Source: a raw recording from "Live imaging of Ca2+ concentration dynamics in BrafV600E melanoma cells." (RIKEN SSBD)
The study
The authors ask what triggers Ca2+ transients in mouse tumour cells, used as a proxy for prostaglandin E2 secretion. They film tumours in living mice and cultured melanoma cells.

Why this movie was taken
It is one of a set of 3-minute recordings of parental or Tbxa2r-knockout cells, taken in sequence in six dishes as medium and then thromboxane receptor agonists were added. This is a medium-only control in serum-starved BrafV600E mouse melanoma cells lacking the thromboxane A2 receptor. Another medium-only step was apparently recorded in this dish 4 min earlier; no washout is recorded. The moment of addition is not recorded (inferred: around the start). Wide-field, 40x, 0.568 µm per pixel; 19 frames about 10 s apart (4 s exposure), 0 to 180 s. Left: GCaMP6s in grey, brighter when cytosolic Ca2+ rises, at fixed contrast. Right: dF/F of the same field, black (0) through red and yellow to white (1 or more), relative to each pixel's 20th percentile over the movie, with field-wide changes subtracted. Movement and focus shifts also appear there; a rise lasting the whole movie does not. Images are binned 5 x 5 and lightly smoothed.

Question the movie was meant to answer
Does Ca2+ change in these receptor-knockout cells during a control recording with medium only, and if so, where and when?

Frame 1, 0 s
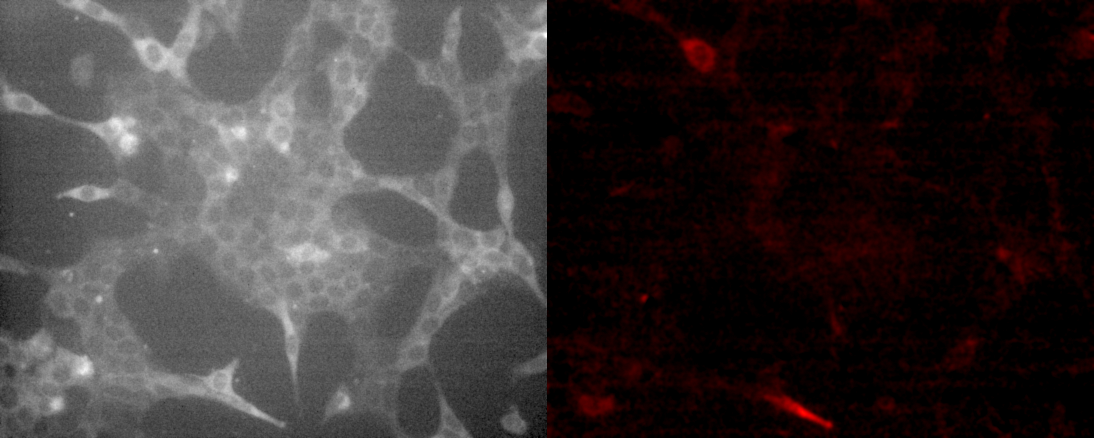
These BrafV600E melanoma cells form a connected sheet with cell-free gaps, bordered by spindle-shaped cells with long processes. GCaMP6s fills their cytosol and is weaker in the nuclei, so many cells appear as rings. Cells like these normally hold cytosolic Ca2+ low by pumping it into the ER and out across the plasma membrane. In other cells, thromboxane A2 receptors usually act through Gq and phospholipase C, and the resulting IP3 releases ER Ca2+. Raised Ca2+ can activate cytosolic phospholipase A2, freeing the arachidonic acid from which PGE2 is made, hence the use of Ca2+ as a proxy. These cells lack the receptor, so a rise here would have to come from another route, such as spontaneous activity or flow-induced stretch or ATP release.

At the start, most of the sheet is near its own baseline. One cell at the upper left margin is moderately above it, with dF/F in its cytoplasmic ring and weaker over the nucleus, which fits a modest Ca2+ elevation. The tapering process of a spindle cell at the lower edge is higher still, from local Ca2+ or from later retraction or movement. The brightest rounded clusters show little dF/F, so their brightness probably reflects thickness, indicator level or steadily high Ca2+. One frame cannot show whether these signals are rising or falling.

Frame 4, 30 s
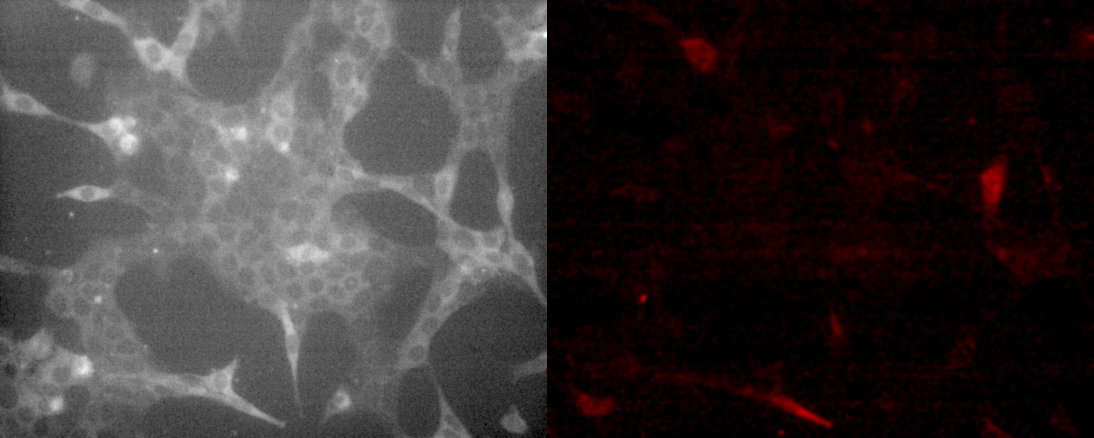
One cell lacking the receptor has begun a Ca2+ transient with no agonist present. It sits in the narrow strand between two gaps on the right of the sheet, was close to baseline through 20 s, and by 30 s its GCaMP6s signal has risen across the whole cell body (dF/F about 0.2) without an obvious shift in outline. That abrupt, cell-wide rise fits Ca2+ released from the ER or entering through the plasma membrane better than movement. The cells joined to it stay near baseline, so no spread to neighbours is visible so far. The same cell also pulsed in the medium-only recording made about 4 min earlier, so it is probably prone to firing. The trigger is unknown: spontaneous IP3-driven release, local ATP or mechanical strain on a stretched cell are all possible, but Tbxa2r cannot be the route.

The upper left cell was still rising when the recording began: its signal peaks at 10 s (dF/F about 0.24), is slightly lower at 20 s and clearly lower at 30 s, while its outline holds. A Ca2+ pulse is the likely reading, with pumps now clearing it. The spindle cell's process at the lower edge remains raised, so its cause is still open. Most of the sheet stays quiet.

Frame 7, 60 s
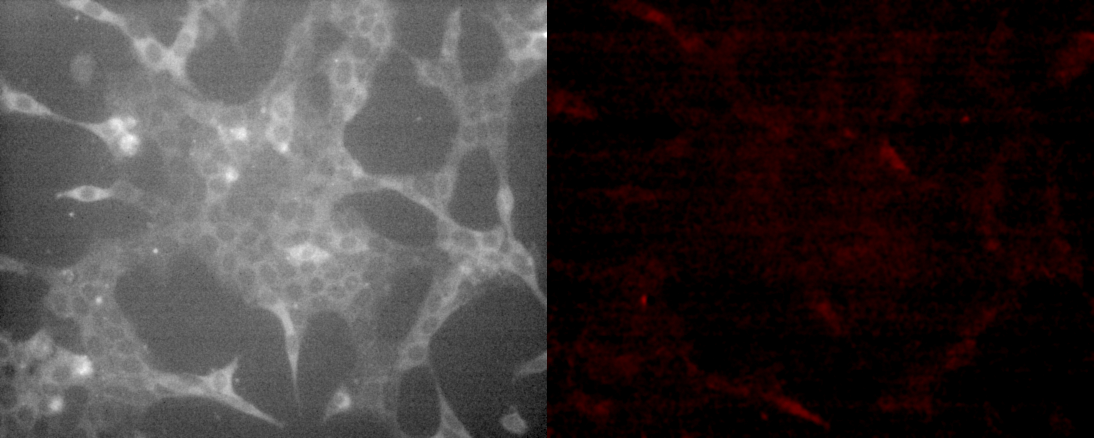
The receptor-knockout cell in the strand between the two gaps completes its Ca2+ transient and returns almost to baseline. Its GCaMP6s signal stays high at 40 s, falls to about half by 50 s and is nearly gone at 60 s, while its outline barely changes. That supports a true cytosolic pulse, with Ca2+ probably pumped back into the ER and out of the cell once release or entry stopped. GCaMP-type indicators lose their signal at roughly 1–5 per second in vitro (PMC5138832), so a fall lasting 10–20 s mainly follows Ca2+ itself. Adjoining cells show no comparable rise, so the pulse appears to be cell-autonomous.

The upper left cell body stays moderately raised through 40 s, then also subsides. As it does, the elongated cell or process joined to its outer end brightens weakly from 40 to 60 s (dF/F about 0.13). This could be a delayed Ca2+ rise passed along the contact, or coincidence.

The lower-edge spindle process dims but remains above baseline. In the spindle cell hanging below the sheet, a weak streak shifts from near the nucleus up toward the sheet, about 13 µm between 30 and 60 s. The cell's outline stays still, so moving cytoplasm or organelles, or a small local Ca2+ signal, are all possible. A weak new patch on the lower left border of the large right-hand gap appears only at 60 s, so a Ca2+ rise and edge movement cannot yet be separated.

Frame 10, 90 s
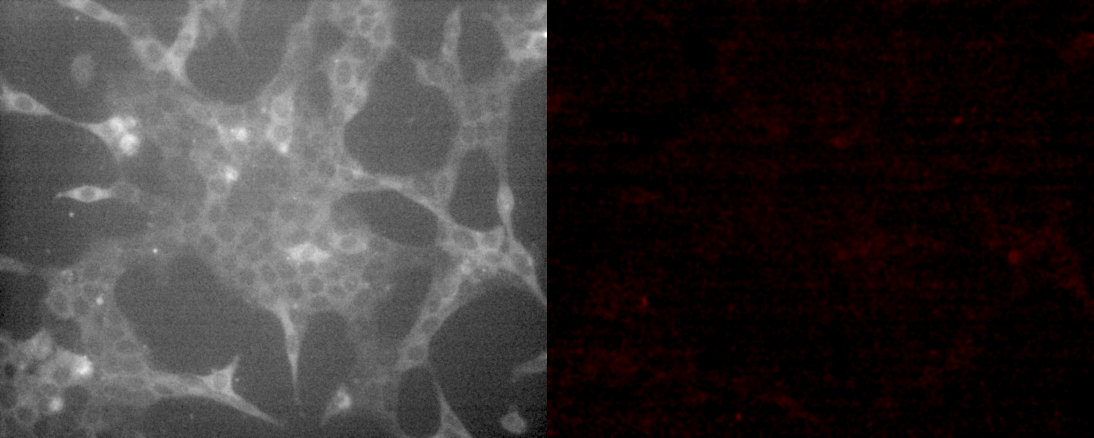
Another receptor-knockout cell fires a brief Ca2+ pulse, at least as strong as the strand cell's, again with no agonist. The faint patch on the lower left border of the large right-hand gap strengthens at 70 s to fill a compact, cell-sized wedge (dF/F about 0.23), then drops almost to baseline by 80 s. Its rapid reversal with no obvious outline change now favours a Ca2+ pulse over edge movement. Neighbours do not follow, so these cells probably fire independently, perhaps through ER release or brief Ca2+ entry.

The lower-edge spindle process keeps declining and is near baseline by 90 s. Its outline and width hold while its brightness falls, so slow recovery from a local Ca2+ elevation is more likely than retraction, though thinning of the process is not excluded. The streak in the hanging spindle cell is also gone.

By 90 s nearly the whole sheet is quiet; the whole field, gaps included, also dims after 70 s, so the loss of faint sheet-wide signal is not evidence of Ca2+ recovery. A faint spot remains where strands meet on the right, about 13 µm from where a similar spot lay at 70 s. It is smaller than a cell and seems to move, so a shifting granule is more likely than a cell's Ca2+ pulse. Medium alone has produced isolated activity so far, without a visible sheet-wide response.

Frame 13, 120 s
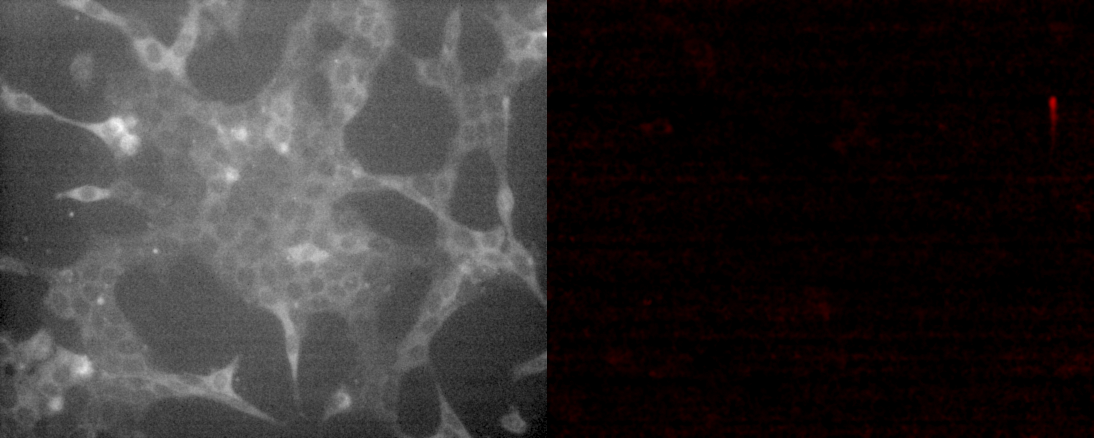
A spindle cell lacking the receptor now shows activity in only part of the cell. It lies along the far right margin and brightens in its long upper process between 110 and 120 s. The GCaMP6s rise is strongest at the distal end (dF/F about 0.18) and fades toward the cell body, which stays near baseline. A local Ca2+ rise is plausible: a thin process has little volume and much membrane, so modest entry or a small ER release could raise Ca2+ there. In cultured oligodendrocytes, spontaneous local Ca2+ transients in processes depend on both store-operated entry and store release (PMC7438061). The cells beside it do not change, which argues against a field-wide focus shift, and the same process brightened once in the recording about 4 min earlier. It has appeared in only one frame here, though, and cytoplasm flowing into the process could look similar.

The tapered cell at the bright upper left cluster shows a faint signal at 110 and 120 s, too weak to call yet.

The small spot where the strands meet is brightest at 100 s and is gone by 110 s; having changed place, it is probably a moving granule rather than a Ca2+ event. A faint streak along the lower left strand at 110 s also vanishes by 120 s, too weak and brief to call a transient. The rest of the sheet remains quiet.

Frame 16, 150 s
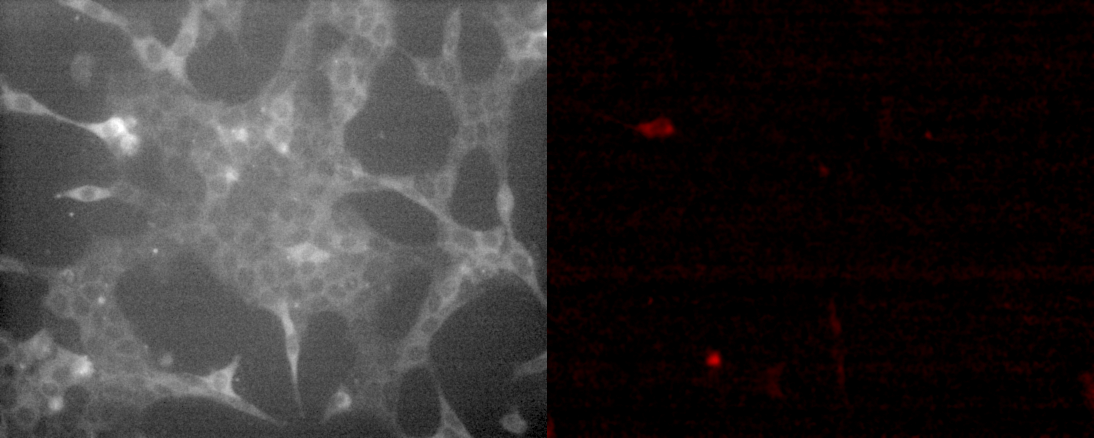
A receptor-knockout cell in the bright cluster at the upper left margin shows a slower, longer rise with no agonist present. It is a tapered cell whose thin process runs out from the sheet and whose rounded end abuts other rounded cells. Its GCaMP6s signal climbs from a trace at 120 s through 130 s to a peak at 140 s (dF/F about 0.15) and is only slightly lower at 150 s, in the body and faintly in the thin process. The rounded neighbour touching it does not brighten and outlines hold, so a cell-wide Ca2+ rise is more likely than a focus shift, perhaps with continued entry or release partly balancing the pumps.

The far right spindle's process stays raised at 130 s, fades by 140 s and is back to baseline by 150 s, without changing place. The signal never reaches the soma, so a brief local Ca2+ event is the best reading, although cytoplasm moving within the process could contribute.

The spot in the lower left gap is probably not signalling: it drifts and sharpens from 130 to 150 s, as a cell or debris settling through the medium would. A blurred patch also enters at the lower right edge from 140 s and looks like another moving object. Faint signals in the hanging spindle cell and the angular cell near it are too weak to call.

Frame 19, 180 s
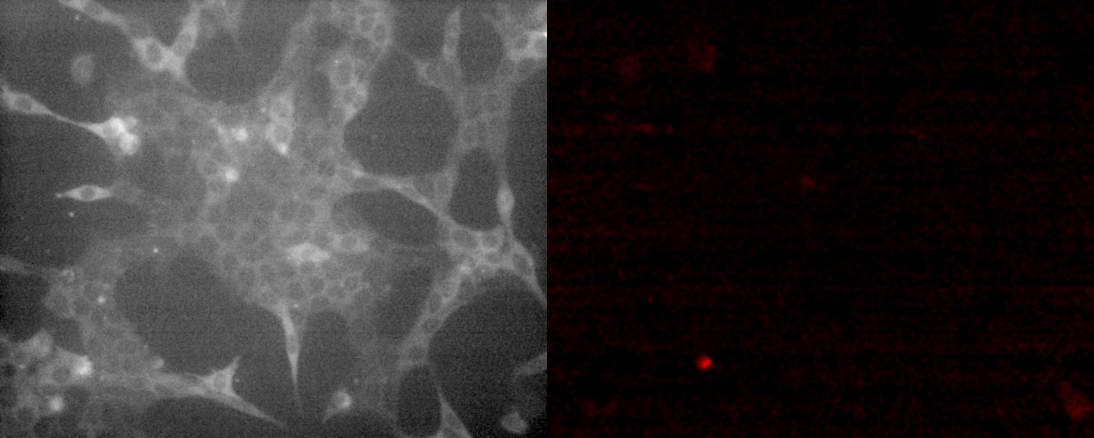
The tapered cell at the upper left cluster ends its rise. Its GCaMP6s signal declines step by step at 160 and 170 s and is weak by 180 s, while its outline changes little and the rounded cell touching it stays steady. This favours a reversible Ca2+ elevation, lasting about 45 s above half its peak, over rounding or a focus shift; pumps probably clear the cytosol gradually as entry or release tails off.

At 180 s, weak signals (dF/F about 0.06) appear in the blurred rounded cell in the upper left gap and in the upper left margin cell that was raised at the start. The gap cell also looks sharper, so focus may contribute, and one frame cannot establish Ca2+ rises. The spot in the lower left gap keeps drifting, supporting a loose particle or cell. The diffuse patch near the lower right edge has moved inward roughly 16 µm since 140 s while nearby cells stay put, as an out-of-focus drifting object would.

Over 3 minutes with medium only, these cells show a few unsynchronised Ca2+ rises without clear spread. Tbxa2r is therefore not required for such activity, but its trigger remains unknown.

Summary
These melanoma cells keep cytosolic Ca2+ low by pumping it into the ER and out of the cell; brief release or entry outpaces the pumps and brightens GCaMP6s. Without Tbxa2r, and with medium only, most of the sheet stays near baseline for 3 minutes while a few cells act separately. A cell at the upper left margin starts raised, peaks at 10 s and subsides by about 60 s. A cell in the strand between the two right-hand gaps pulses, rising by 30 s, holding at 40 s and nearly gone by 60 s. A cell bordering the large right-hand gap gives an equally strong, shorter pulse: it appears at 60 s, peaks at 70 s and falls by 80 s. The far right spindle cell's process brightens at 120–130 s without its soma. A tapered cell at the upper left cluster rises from a trace at 110–120 s, peaks at 140 s and declines steadily to a weak signal by 180 s. The only hint of spread is a weak signal at 40–60 s in the elongated cell or process joined to the upper left cell.

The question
Yes, Ca2+ probably changes, but in only a handful of receptor-knockout cells, at different times and mostly at the sheet margins or in strands. The strand cell (30–60 s), the gap-border cell (60–80 s) and the tapered cluster cell (about 120–180 s) are the best evidence, because each rises and recovers in place while neighbours stay steady. The upper left cell (0–60 s) is likely. The far right process (120–140 s) and the lower-edge process (declining over 0–90 s at constant width) fit local Ca2+ changes, but cytoplasmic flow or thinning is not excluded. The medium-only recording made about 4 min earlier shows similar isolated pulses, some in the same cells, which favours ongoing activity. Without a marked addition time, or a recording free of any addition, the movie cannot separate spontaneous activity from a response to medium. A rise lasting throughout, or one shared by the whole field, would be missed.

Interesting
1. Pulse length differs between cells: roughly 20–25 s in the strand cell, about 45 s in the tapered cell. In the earlier recording the strand cell's pulse was about three times larger in dF/F but similarly brief. Brief ER release versus continued entry could explain the difference between cells. Confidence is low with so few examples. Ca2+-free medium, a Gq inhibitor or thapsigargin, with faster imaging, would test it.

2. The likely Ca2+ rises here occur mainly in cells bordering gaps, while the packed interior stays quiet. Edge cells may be under more tension or more exposed to flow. Confidence is low: in the earlier recording one of the strongest pulses came from a cell just inside the sheet, and blur in the thicker sheet could hide small rises. Confocal mapping over many fields, with gentle flow, Piezo1 block or apyrase to remove ATP, would help.

3. Some cells appear to be repeat responders. The strand cell and the far right process were each active in both recordings of this dish, and probably the tapered cell too. The upper left margin cell brightened at the end of the earlier recording and was raised at the start of this one, which could be one long rise or two. Confidence is moderate for the strand cell and far right process, low for the others; the upper left cell's faint signal at 180 s occupies one frame. Longer continuous recordings with a Ca2+-insensitive reference dye would separate recurrence from focus drift.

